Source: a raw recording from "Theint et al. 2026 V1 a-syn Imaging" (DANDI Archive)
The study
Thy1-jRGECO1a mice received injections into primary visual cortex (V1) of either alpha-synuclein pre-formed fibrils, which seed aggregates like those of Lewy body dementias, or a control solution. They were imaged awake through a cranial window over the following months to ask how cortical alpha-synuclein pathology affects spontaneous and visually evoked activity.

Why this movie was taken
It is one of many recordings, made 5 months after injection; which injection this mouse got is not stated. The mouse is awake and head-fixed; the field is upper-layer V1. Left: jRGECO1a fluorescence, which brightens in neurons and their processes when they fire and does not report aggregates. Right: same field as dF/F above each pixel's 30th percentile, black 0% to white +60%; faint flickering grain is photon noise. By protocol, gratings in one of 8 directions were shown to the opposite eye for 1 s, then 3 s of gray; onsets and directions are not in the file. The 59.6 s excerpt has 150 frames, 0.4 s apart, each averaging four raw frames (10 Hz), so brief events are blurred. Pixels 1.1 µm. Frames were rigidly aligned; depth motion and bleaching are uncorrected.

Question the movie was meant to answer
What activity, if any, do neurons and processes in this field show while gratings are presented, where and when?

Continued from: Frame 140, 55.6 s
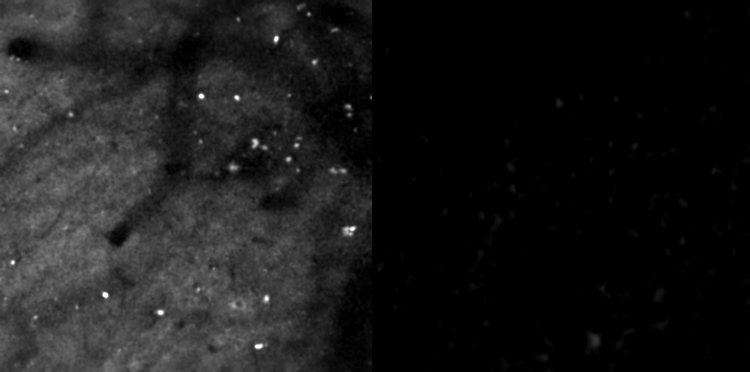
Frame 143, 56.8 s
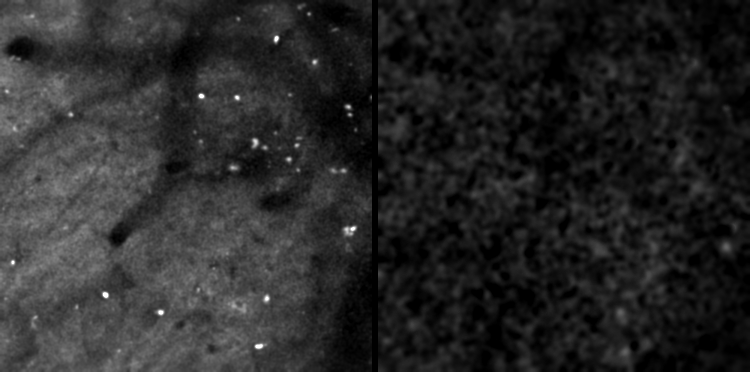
The neuropil goes from one of its quietest states to a weak lift across the whole field, with no neuron convincingly firing. At 56.0 s nearly all tissue is at or below baseline, and the small element between the lower edge and the ring-like probable soma is no longer seen. A weak, brief transient would vanish within one step with this indicator, so its loss neither supports nor excludes firing.

The lift begins in the upper tissue at 56.4 s and reaches the lower tissue by 56.8 s. Activity spreading through local processes could produce this order, but so could tissue tilting through the focal plane, and the ring looks flatter at 56.8 s. Neuropil activity shared over the field is a third possibility. The frames do not separate these.

The flatter ring weakens the faint signal at its margin as evidence of firing; the one by the edge spot cluster is probably displacement. No grating response can be identified.

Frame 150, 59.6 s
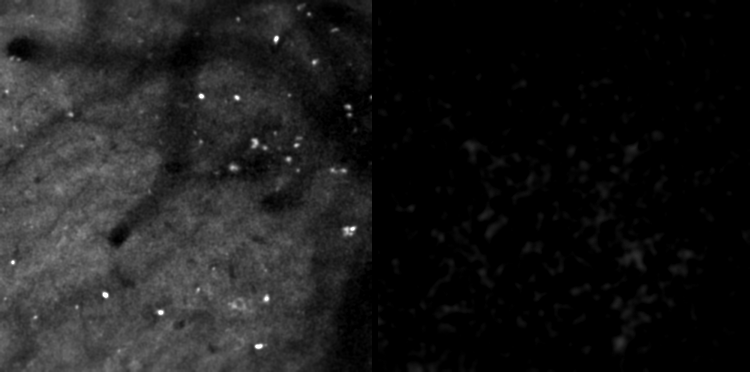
A process beside the oblique vessel gives one of the clearer single-element signals of the recording, probably a dendrite taking in calcium. It starts as a faint spot at 57.2 s, extends into a streak about 50 µm long at 57.6 s, is still as bright at 58.0 s and leaves a small remnant at 58.4 s that is lost by 59.2 s. The rise over two frames, the shape of a process and a signal held for nearly a second fit repeated firing better than a shift. If this is the streak of 54.8 s, vessel movement is a less likely cause there too.

The ring-like probable soma brightens at 58.8 s, with faint surrounding neuropil, and fades by 59.2 s. Its rim lights as it did at 1.2 s, and one frame is long enough for a brief burst with this fast indicator, though focus could still contribute.

By 59.6 s nearly everything, vessels included, is at or below baseline, while the static spots are unchanged, so this is not a loss of light. Overall, the movie supports sparse, brief local activity. The field-wide lifts and lows recur at close to the 4 s trial length, but with onsets missing and some movement sharing that rhythm, no grating response is established.

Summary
Neurons in upper-layer V1 admit calcium when they fire, and jRGECO1a reports it in somata, dendrites and axons, with a signal that halves in 0.11–0.18 s in anaesthetised mice of these lines (PMC6181368). Here activity was sparse, brief and mostly local. A structure at the lower edge, probably a soma or thick dendrite, peaked at 18.0, 22.0, 25.6, 30.0, 33.2 and 41.2 s; its neighbour lit at 32.4–32.8 s. A curved process beside the ring-like probable soma lit at 2.0, 28.8 and 37.2 s, by 30–45%. The ring itself lit at 1.2, 6.8, 46.0–46.8 and 58.8 s, a second small ring-shaped cell at 22.4 and 53.2 s, and a probable dendrite beside the oblique vessel at 57.2–58.4 s. The lower neuropil had its clearest regional rise at 32.4 s, fading in steps by 33.2 s. Broader lifts and lows came and went over the whole field. Static spots kept their brightness through the lows, so detected light was not lost. Coherent neuropil activity, stray light and depth shifts remain possible, and the 18.0 s lift was probably largely movement.

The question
The movie answers this in part. It shows where and when candidate activity occurs: the edge structure, the curved process, the ring-shaped somata, the lower neuropil (32.4–33.2 s) and the process beside the oblique vessel. It also shows a rhythm at the trial length. The field-wide signal has its main spectral peak at 4.0 s, stronger than chance fluctuation would give, and the edge structure and curved process share it. Two of three other grating recordings show a clear peak near 4.0 s (the third, from this mouse, is weaker, near 4.1 s), and two spontaneous recordings, one from this mouse, do not. Something is therefore probably locked to the trials. Whether it is a neural response is not settled, because tissue shadowed by vessels, the dark field margin and one static spot sensitive to depth follow the same rhythm. Trial-locked movement or stray screen light could contribute. Onsets and directions are missing, so no single event can be assigned to a grating, and tuning cannot be judged. The movie cannot reveal the injection or any effect of alpha-synuclein.

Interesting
1. The edge structure peaked every 3.2–4.4 s from 18.0 to 33.2 s, missed a turn, and returned 8.0 s later. It could be a broadly tuned cell driven on most trials, or one following stimulus-evoked arousal. Firing is likely, since at several peaks vessel shadows and static spots changed little; stimulus locking is plausible but unproven. Aligning many trials to recorded onsets, with blank trials and a field centred on it, would test this.

2. The whole neuropil brightens and dims together. In other work V1 neuropil is coherent over at least 200 µm and responds reliably to gratings (PMC5519560), so uniform change need not be an artefact. The rise at 32.4 s, which spared the shadowed tissue, is the best case for activity; that at 18.0 s, where the shadow rose more, is the best case for movement. A calcium-independent second fluorophore, with the screen shielded, would separate them.

3. Compact static spots mostly persisted without transients of their own. jRGECO1a accumulates in lysosomes (PMC6181368, PMC4846379), so they are probably that, or lipofuscin. Their lack of activity is fairly secure, their identity a guess. Spectral imaging, then lysosomal and phosphorylated alpha-synuclein staining of the same tissue, could identify them.

